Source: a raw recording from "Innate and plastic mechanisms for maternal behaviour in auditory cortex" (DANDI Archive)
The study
The authors image calcium in excitatory or inhibitory neurons of the auditory cortex of female mice during pure tones, recorded pup distress calls and calls morphed in tempo. They ask how much of the cortex's sensitivity to pup calls is innate, and how experience with pups and oxytocin shape it.

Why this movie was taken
It is one of many recordings. This C57BL/6 pup-naive virgin was never co-housed with pups and is a control for hearing calls under the microscope on three consecutive days; this is day 2, imaging region 3. Prototypical calls (the most common interval between syllables; j6a, j6b) and a non-prototypical call (j1a) were played; sound times are not stored. In vivo two-photon imaging of a calcium indicator (type not recorded) in excitatory neurons; a cell brightens as calcium rises with firing. One grey panel, 228 frames about 0.26 s apart, 0 to 58.11 s on the clip's own clock, an excerpt from raw frames 605-838 of 1220. A 7-frame running mean (1.8 s) blurs fast changes; spatial smoothing, fixed contrast, no correction of motion or bleaching. Fine flicker is photon noise. Scale not recorded; the picture may be rotated or mirrored.

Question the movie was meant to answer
Do excitatory neurons in a pup-naive virgin's auditory cortex change in calcium while prototypical and non-prototypical calls are played, and if so which cells and when?

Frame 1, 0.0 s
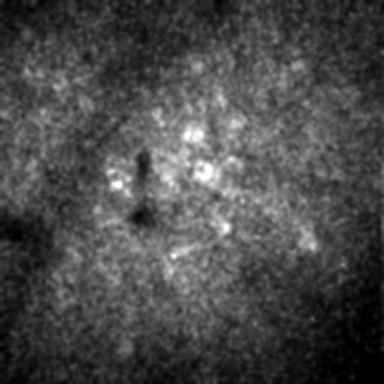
Excitatory neurons in the auditory cortex of an awake-or-anaesthetised-unspecified virgin mouse sit here in a mesh of their own dendrites and axons. When such a neuron fires, calcium enters through voltage-gated channels and binds the indicator, which brightens, then dims over roughly a second or more as pumps and buffers clear the calcium. Sound reaches these cells mainly through the auditory thalamus and neighbouring cortical cells, while local inhibition, not labelled here, limits which of them fire. The experiment asks whether pup calls, at prototypical or altered tempo, recruit particular cells in an animal with no pup experience.

At the start, only a handful of cell bodies stand out from a diffuse glow of neuropil. The clearest, near the centre, is a bright ring around a darker core, as expected when indicator fills the cytoplasm but is largely kept out of the nucleus. A paired bright body lies nearby, a patchy cluster lies across the dark gaps, and a thin bright streak is probably a dendrite. The dark gaps are probably blood vessels, which carry no indicator. One frame cannot separate recent firing from high resting calcium or strong indicator expression, so these cells are candidates, not responders.

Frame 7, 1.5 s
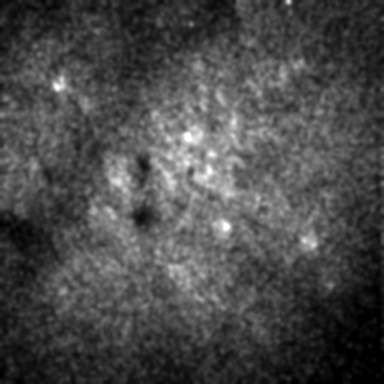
Activity looks cell-specific here, on top of neuropil that starts high and begins to settle. The central ring-shaped neuron dims steadily over the 1.5 s, losing nearly a fifth of its brightness. This fits calcium being cleared after firing that began before the clip, so its initial brightness was probably not just strong indicator expression. Meanwhile a cell body in the far patch of tissue, beyond the dark band, brightens from about 0.5 to 0.8 s and stays bright, probably after firing of its own. The compact cell below the centre stays bright, as does a larger outer neuron farther out on the side away from the gaps.

The dendrite-like streak is gone by about 0.5 s. Brief calcium entry along a dendrite could look like this, but the tissue pattern is also shifting slightly, so focus may contribute. The surrounding neuropil is brightest near 1.0 s, possibly from shared background activity, and then starts to fall. Without sound times, none of this can be tied to a call.

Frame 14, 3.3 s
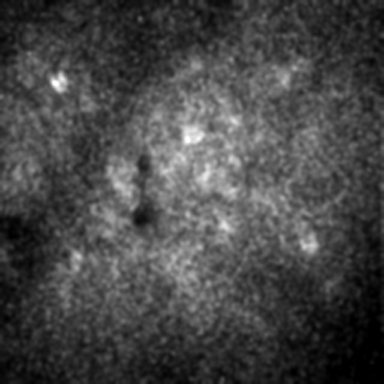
Several separate neurons are bright at once, which could be shared activity, but the tissue is also shifting a little. The far-patch cell dips near 2.6 s and climbs again by 3.1 to 3.3 s, as a second bout of calcium entry would do. The outer neuron, farther out on the side away from the gaps, peaks near 2.0 s and stays bright, and a cell in the upper outer tissue rises by a fifth to about 3.1 s. The compact cell below the centre fades by about a fifth between 1.0 and 3.1 s, which is only a little more than noise; calcium clearance would fit.

The whole tissue pattern departs gradually from its starting form while the picture slides by about one pixel, so a small change in depth could add to any of these changes. The far cell's double rise is harder to explain by one slow slide and is the best candidate for firing. The uppermost central neuron stays bright without a change beyond photon noise. The neuropil keeps falling from its early high, so nothing suggests a new, broad recruitment.

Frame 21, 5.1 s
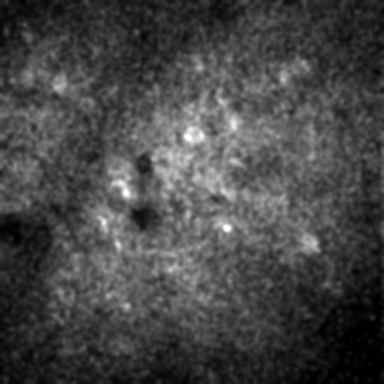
The far-patch neuron reaches its highest calcium here, at about 4.1 s, then dims steadily to 5.1 s. A second burst of firing followed by clearance fits this rise and fall, which nearly doubles the cell's starting brightness. A small spot near the lower outer margin, beyond the lower gap, brightens from about 3.1 to 4.6 s and is gone by 5.1 s; a flash this long in averaged frames may come from only one or two raw frames, so a brief neurite event is plausible.

From about 4.6 s a broken string of bright points appears beside and below the lower vessel-like gap, with a spot far below it. They brighten together, as one dendrite or axon would if calcium rose along it.

Caution is needed, because the tissue pattern is farthest from its usual form near 3.6 s and then moves back. A slight shift in depth could therefore have helped the small spot appear and the outer neuron stay bright. The two vessel-like gaps themselves do not change beyond photon noise. The neuropil continues to settle, without a surge.

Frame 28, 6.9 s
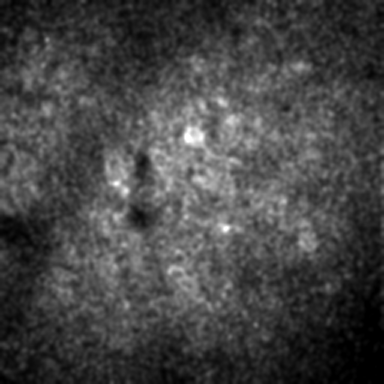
The early active neurons are now quiet or dimming together, and a neurite gives its own brief signal. The far-patch cell falls to its surroundings by about 6.1 to 6.4 s, completing a decline of about 2 s that fits calcium clearance. The outer neuron and the cell in the upper outer tissue also dim by roughly a fifth between 5.1 and 6.9 s. The tissue pattern returns to its usual form by about 6 s, so for these two the end of a small shift could contribute.

The broken string below the lower vessel-like gap and its far-below spot stay bright to about 6.1 s, then fade together. Their shared time course suggests one process, probably a dendrite or axon, in which calcium rose briefly; this first event overlaps the settling of the tissue, so it is not yet secure.

The uppermost central neuron remains bright, but its outline varies only as much as photon noise would make it. Steady resting calcium or strong indicator expression explains that better than renewed firing. The neuropil shows no surge.

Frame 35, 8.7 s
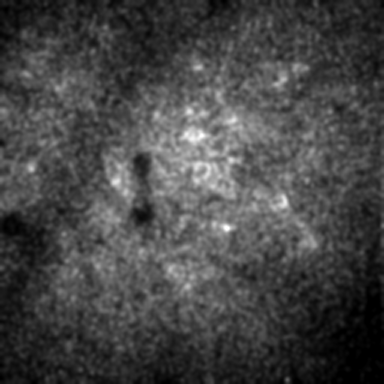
Two or three neurons begin to brighten together near the end of this interval, which points to a new bout of sparse firing. The central neuron just below the uppermost cell, in the same place as the bright ring at the start, rises from about 8.2 s and by 8.7 s shows a ring of cytoplasm around a dark core, probably its nucleus. By 8.7 s a hooked edge, part of another cell body, brightens farther out on the side away from the gaps, and the cell in the upper outer tissue also gains brightness.

Calcium entry is the better explanation than motion. The vessel-like gaps and the rest of the tissue pattern stay within photon noise, whereas a depth shift should alter many structures at once. The running mean makes each onset appear up to about 0.8 s early, so the true starts are probably nearer 9 s.

The uppermost neuron and the compact point below the centre stay bright without a reliable change, and the neurite spot far below the lower gap fades to its resting level.

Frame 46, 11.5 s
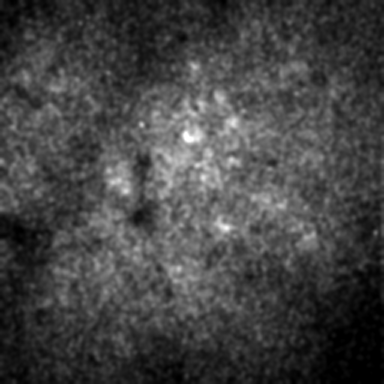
The neuron with the hooked edge, on the side of the central group away from the gaps, gives clear evidence of firing. It fills into a compact bright body by 9.7 s, about two thirds brighter than before, while the vessel-like gaps and the surrounding tissue pattern stay unchanged within photon noise. Calcium entry during a burst of spikes would brighten one cell this way. It remains bright to about 10.2 s and falls most of the way back by 11.3 s, as calcium clearance would do, although the running mean hides the true onset and decay.

It does not act alone. The central ring-shaped neuron peaks at about 9.2 s, slightly earlier, and sinks back by 11.3 s. The cell in the upper outer tissue peaks near 10.2 s, then dims. Spread-out cells rising within about a second of each other suggests shared input or a common network event. The neuropil rises only about 3% at 9.5 s, so recruitment is still sparse.

The uppermost neuron shows no change beyond noise. Without sound times the event cannot be assigned to a call.

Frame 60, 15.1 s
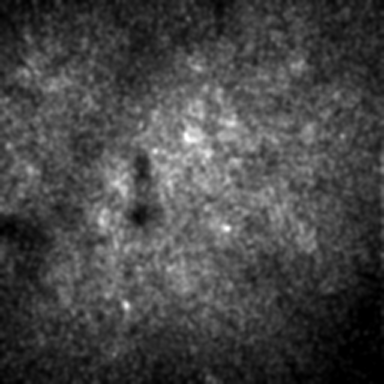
The excitatory neurons fall quiet again after the earlier activity, and no wave of recruitment crosses the patch. The hooked-edge neuron completes its return to rest by about 12.3 to 13 s. The outer neuron loses about a quarter of its brightness between 11.3 and 12.3 s, and the cell in the upper outer tissue also fades to its lowest level by about 12.3 s. Calcium clearance after firing would account for these declines.

The uppermost central neuron and the compact point below the centre stay bright, with no change in either beyond photon noise. Persistence like this suggests high resting calcium or strong indicator expression, not repeated responses.

From about 14.8 s the small spot far below the lower vessel-like gap brightens again, together with points along the string leading up to the gap. It lit up in the same way near 5 to 6 s. The whole set returns while the gaps stay the same, so a brief rise of calcium in one dendrite or axon is more likely than a new structure coming into focus.

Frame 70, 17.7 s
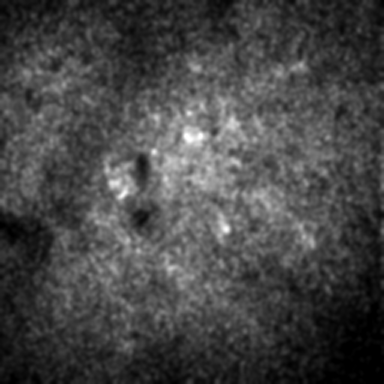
The neurite below the lower vessel-like gap has a brief calcium event and then switches off. Its far-below spot and the string of points leading up to the gap are bright together from about 15.4 to 16.4 s and have largely faded by 16.9 s. The spot roughly doubles its resting brightness. A plateau that lasts about as long as the averaging window suggests that most of the light came from two or three raw frames, about half a second, which suits a short burst of spikes invading an axon or dendrite.

As it fades, the neuron across the gaps changes. A curved edge on its lower side brightens from about 16.9 s and is strongest at 17.7 s, giving a partial ring of cytoplasm. Brief firing would do this, though one edge alone could also be a neighbouring process.

Motion is a weak explanation, because the gaps and the background pattern stay within photon noise throughout. The point below the centre and the uppermost central neuron show no reliable change, and the neuropil shows no general surge.

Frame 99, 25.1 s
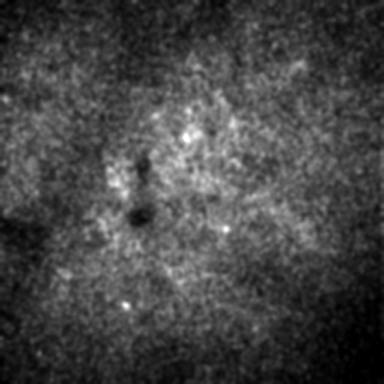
The small excitatory neuron just below the uppermost central cell has a clear bout of firing. Its cytoplasm brightens from about 18.4 s, peaks near 19.5 s at about one and a half times its resting level, and shows a bright ring around a dark core, probably the nucleus. It has dropped by 20.5 s and merges with the neuropil by 21.0 s, so the calcium was cleared within a second or two. By position and shape this is the central ring-shaped neuron seen bright at the start and again near 9 s.

Focus does not explain it. The vessel-like gaps, the point below the centre and the rest of the tissue pattern hold within photon noise while this one cell rises and falls.

The bright lower edge of the neuron across the gaps has faded by about 18.4 to 18.9 s. From about 21.5 to 24 s the patch is quiet. Then, from 24.6 s, the spot far below the lower gap lights up again with part of its string, a third brief neurite event. The uppermost neuron stays bright without a secure change, and activity remains sparse.

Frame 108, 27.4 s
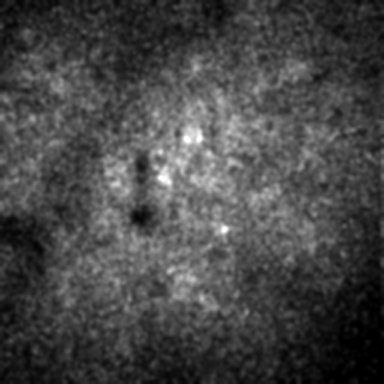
A neuron beside the upper vessel-like gap, on the side facing the central group, now shows a probable bout of firing. Its body stands out from the neuropil by 27.1 s and is stronger at 27.4 s, while both gaps and the surrounding pattern stay within photon noise. Calcium entry during spiking would brighten one cell in this way. Because the running mean is centred, the real onset may be several tenths of a second later than it appears. A faint process below the lower gap brightens over the same period, and the neuropil gains about 3%, so some shared drive is possible but not strong.

Earlier in the interval the neurite completes its event. The spot far below the lower gap peaks near 25.6 s, at about twice its resting level, and fades by 26.6 s with its string. The fall within about a second is consistent with calcium being cleared from a thin process, and no depth shift is evident to account for it.

The uppermost neuron stays bright, without a change beyond noise.

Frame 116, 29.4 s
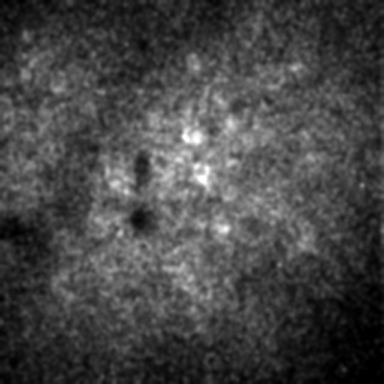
Firing seems to pass from one neuron to another about two seconds apart. The neuron beside the upper vessel-like gap stays bright to about 28.7 s and is back at its resting level by 29.2 s. The small central neuron just below the uppermost cell brightens from about 28.2 s, first along its lower edge, and forms a ring around a dark core by 29.2 s, as calcium entry into its cytoplasm would do. The two cells lie a short distance apart, but nothing here shows that one drives the other.

Focus is a weaker explanation. The gaps and the rest of the tissue keep their pattern within photon noise, and a depth shift would not be expected to swap two cells cleanly.

This is the same central ring-shaped neuron seen near 9 and 19 s. Its return about every 10 s could reflect a repeated stimulus or its own rhythm, and without sound times these cannot be separated. The uppermost neuron stays bright without a reliable change, and the neuropil, slightly raised near 27.6 s, settles again.

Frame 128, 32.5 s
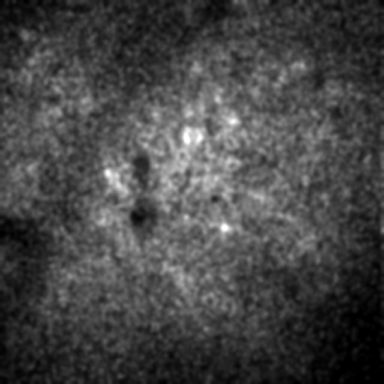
The small central neuron ends its bout of firing, and the neuron across the vessel-like gaps becomes active next. The central ring stays bright to about 30.5 s, is much fainter by 31.2 s and is near rest by 31.7 s. Even allowing for the running mean, the brightness lasted only a second or two, which fits a short burst followed by calcium clearance.

Across the gaps, the upper edge of that neuron's cytoplasm brightens from about 31.2 s and is a bright slanted edge by 32.3 to 32.5 s, roughly a third above its earlier level. Calcium entry is the simplest reading, though only part of the cell changes, so an overlapping process could contribute.

Neither change needs motion. The gaps and background pattern at 31.5 s are as stable as at any other time, and apparent changes in their margins are within photon noise. The hooked edge beside the central neuron is a faint lasting structure with no reliable change. The uppermost neuron stays bright, and the neuropil shows no general surge.

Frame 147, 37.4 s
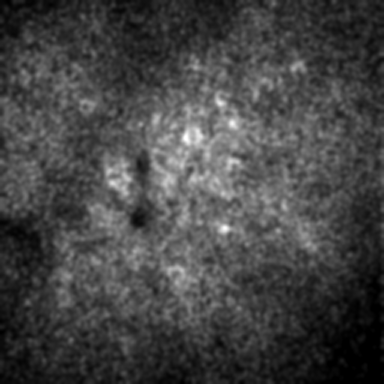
A brief calcium event in the neurite is the main activity here, and then the patch goes quiet. The spot far below the lower vessel-like gap brightens from about 33.3 s, peaks near 34.3 s and has mostly faded by 35.3 s. Points along the string beside and below the gap rise with it, as they did near 5, 16 and 25 s. Repeated co-activation of the same points supports one axon or dendrite that is invaded by spikes from time to time.

Just before this, the bright edge of the neuron across the gaps holds to about 33.3 s and returns to its earlier level by 33.8 to 34.3 s. That fits clearance after a short bout of firing, and there is no convincing later brightening of the cell.

The vessel-like gaps and the background pattern do not change beyond photon noise, so tissue motion is not needed to explain either event. The uppermost neuron stays bright, with its variable outline within noise. From about 36 to 37.4 s no cell gives a response, and the neuropil is near its lowest level.

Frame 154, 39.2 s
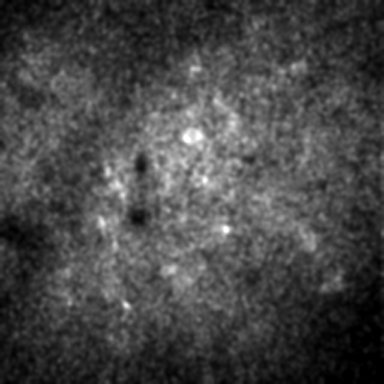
A neurite and a separate neuron become active almost together, with a small lift in the neuropil. From 38.7 to 39.2 s a broken string of bright points forms from beside the lower vessel-like gap down to the recurring far-below spot. These points rise and fall as a set, so they probably belong to one dendrite or axon in which calcium has just risen.

Near the lower outer edge of the tissue a dim patchy body, probably a neuron, brightens from about 38.4 s and is more than half again above its earlier level by 39.2 s. The neuropil steps up by about 4% from its preceding level over the same half second, mainly around the central group and below it. Shared input is possible, but the lift is small and uneven.

Motion is the weaker explanation, because the gaps and the remaining tissue pattern stay within photon noise. The neurite returns only about 5 s after its last event, so it does not keep a strict rhythm of about 10 s. The uppermost neuron stays bright, with no reliable change.

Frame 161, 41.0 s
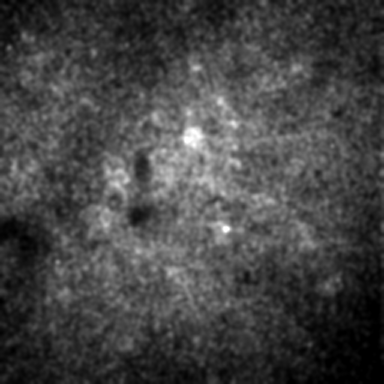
The neurite switches off quickly while the lower outer neuron fades more slowly, a difference that fits calcium handling in a thin process and a cell body. The string and its far-below spot stay bright to 40.4 s and are almost gone by 40.7 to 41.0 s. Because they last about one averaging window, most of the signal probably came from two or three raw frames, around half a second. The neuron near the lower outer edge peaks at about 39.9 s and is still clearly above rest at 41.0 s, having lost under half of its gain. A larger volume usually clears calcium more slowly, and the cell may also have fired for longer.

A sudden jolt of the cortex would change both together and disturb the vessel-like gaps. Instead the gaps and the background pattern stay within photon noise before and after 40.7 s, so a real calcium event is more likely.

The neuropil returns most of the way to its earlier level. The uppermost neuron and the point below the centre stay bright, with no change that exceeds noise.

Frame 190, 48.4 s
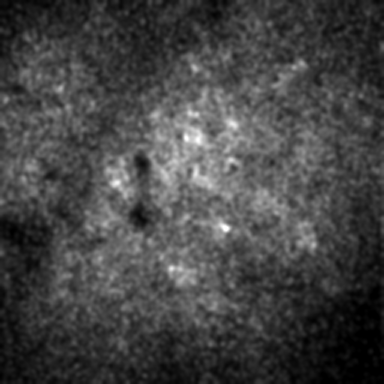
The excitatory neurons are mostly quiet here, and the last active cell returns to rest. The neuron near the lower outer edge dims from 41.0 to about 43 s, so its fall from the earlier peak takes about three seconds, consistent with calcium clearance from a cell body. No other neuron rises clearly above photon noise between 43 and 48.4 s, and the neurite string stays dark throughout.

The uppermost central neuron is about a tenth dimmer at 47 to 48 s than at 41 to 42 s. Slow clearance would fit, but a dip of this size is little more than noise in this cell, and its changing outline is not a reliable sign of a ring or a filled nucleus. The rings and spots that seem to come and go across the gaps and farther below the centre are likewise within noise.

The vessel-like gaps and the background pattern are stable, so the quiet reflects the cells and not loss of focus. The neuropil stays near its lowest level. A gap of several seconds without events shows how sparse the activity is.

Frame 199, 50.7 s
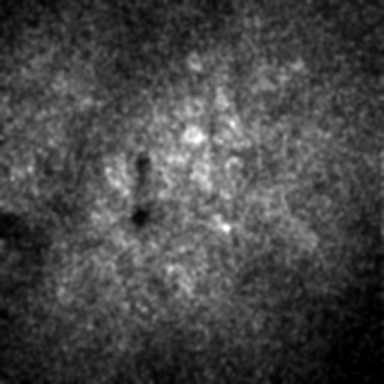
The small central neuron just below the uppermost cell probably fires again, more weakly than before. It gathers into a patchy ring from about 49.2 s, peaks near 50.2 s at about a fifth above its resting level, and begins to soften by 50.7 s. Its place and shape match the ring seen near 9, 19 and 30 s, so this is best read as the same cell taking in calcium again, after missing the turn expected near 40 s if it followed a cycle of about 10 s.

The neuropil rises by only about 1 to 2% around the same time, so no broad recruitment accompanies it. A depth shift is not needed, because the vessel-like gaps and the background pattern stay within photon noise.

The uppermost neuron remains bright, but the differences in its outline and brightness since 48.4 s are too small to show renewed firing. The faint ring above it is a lasting structure whose apparent return is also within noise. The patchy body farther below the centre and the thin processes on the side away from the gaps likewise show no secure change.

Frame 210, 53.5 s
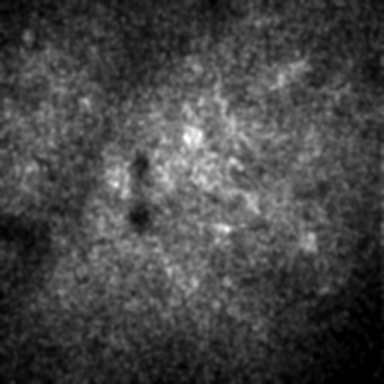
Several structures on the side of the central group away from the vessel-like gaps brighten within about a second of each other, so shared input to separate cells is plausible. At about 52.2 s a wedge-shaped structure, probably part of a neuron or a dendrite, brightens between the central group and the outer tissue to about half again its resting level, and is still bright at 53.5 s. A slanted streak in the upper outer tissue, in the same place as the cell active in the first seconds and near 10 s, rises from about 52.5 s and stays up. Farther out, the compact outer neuron that was bright in the first 5 s rises more slowly by about a quarter and remains bright.

Calcium entry fits better than a depth shift. The gaps and the background pattern hold within photon noise, and only these few structures change. The differing courses, one abrupt and two sustained, also suggest separate activity.

The small central neuron stays slightly raised to about 53 s. The point below the centre and the uppermost neuron show no reliable change, and the neuropil shows no general surge.

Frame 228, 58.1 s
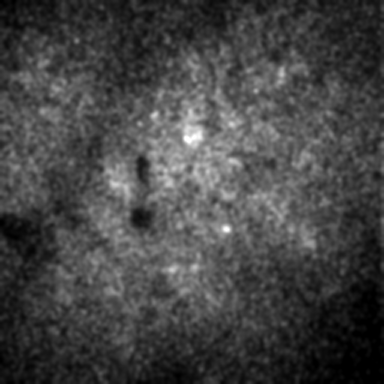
The neurite below the lower vessel-like gap has one more brief calcium event, and the outer neurons begin to settle. Its far-below spot brightens from about 54.0 s, stays bright to about 55.6 s and is back near rest by 57 s; points along the string rise with it. The wedge near the central group is back at rest by about 54.3 to 54.8 s, after less than three seconds.

The compact outer neuron stays bright to about 56.3 s, then loses most of its gain by 58.1 s, as slow calcium clearance would do. Its ring-like look at 56.6 s is not secure against photon noise. The streak in the upper outer tissue stays bright to the end, so that cell may still be active.

The gaps and the background pattern do not change beyond noise for most of this time. The uppermost neuron stays bright throughout, and the neuropil shows no surge. Over the clip, sparse firing is likely, with the hooked-edge neuron near 9.7 s and the central ring-shaped neuron near 19 and 30 s the clearest cases, but none can be tied to a call.

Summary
Excitatory cortical neurons take in calcium when they fire, and the indicator reports that rise until pumps and buffers clear it. Input from the thalamus and from neighbouring cells drives them, and unlabelled inhibition can keep firing sparse. Here about ten cells or processes brighten, one or a few at a time. The far-patch cell rises twice and peaks at 4.1 s, with an outer and an upper outer neuron also bright. The central ring-shaped neuron is bright at 0.0 s and again near 9, 19 and 30 s, and more weakly near 50 s. The hooked-edge neuron peaks at 9.7 s, a vessel-side neuron near 27.6 s, part of the neuron across the gaps near 32 s, a lower outer neuron at 39.9 s, and a wedge-shaped structure near 52.7 s. A neurite below the lower gap lights up along its length near 5, 16, 25, 34, 40 and 55 s. The uppermost neuron stays bright without a change beyond photon noise. The tissue pattern shifts slightly in the first 5 s or so; after about 6 s neither it nor the vessel-like gaps change more than noise, so most later events are probably calcium and not motion. The neuropil starts about 9% high, then varies by only a few percent.

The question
Yes in part: some excitatory neurons change in calcium while the recording with calls runs. The hooked-edge neuron (8.7-11.3 s) and the central ring-shaped neuron (18.4-20.5 and 28.7-31 s) are the best cases, because one cell rises and falls while its surroundings hold steady. The vessel-side neuron (27.1-28.7 s), the lower outer neuron (38.4-43 s) and the repeating neurite are also good. The far-patch cell (0.5-6 s) is less secure, because the tissue was shifting slightly then. The movie does not show whether calls caused any of these changes, or whether prototypical and non-prototypical calls differ, because sound times are missing. Activity is sparse, which argues against strong broad recruitment, but averaging and photon noise could hide small responses. In other work on mouse auditory cortex, burst responses to a trained sound were found in about 5% of layer 2/3 neurons and were largely absent in untrained mice [PMC7459331].

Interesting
1. The central ring-shaped neuron is active near 0, 9, 19, 30 and 50 s, about every 10 s with one turn missed, and the neurite is often active about midway between. This could follow a repeated stimulus or an internal rhythm. Confidence that the events are calcium is fairly high; confidence in the rhythm is low. Test by aligning raw traces to sound times, and compare with shuffled times.

2. The uppermost neuron is bright in every part of the clip and often looks filled, yet does not vary beyond noise. This could mean sustained firing, high resting calcium or excess indicator; in other work, calmodulin-based indicators can accumulate harmfully in the nucleus [PMC5904127]. Persistence is clear, cause uncertain. Test with a depth stack, nuclear-to-cytoplasmic ratios, and cell-attached recording or silencing.

3. The string of points beyond the lower vessel-like gap and its far-below spot brighten together six times, each for roughly half a second to a second. It is probably one axon or dendrite with brief calcium events, with fairly high confidence after 6 s. In another recording of this region the tissue really did move, blurring the gaps, and the spot did not light up then, but it did flash when the gaps were sharp. Test with unaveraged frames, fast volumetric imaging and tracing of the process to its cell body.

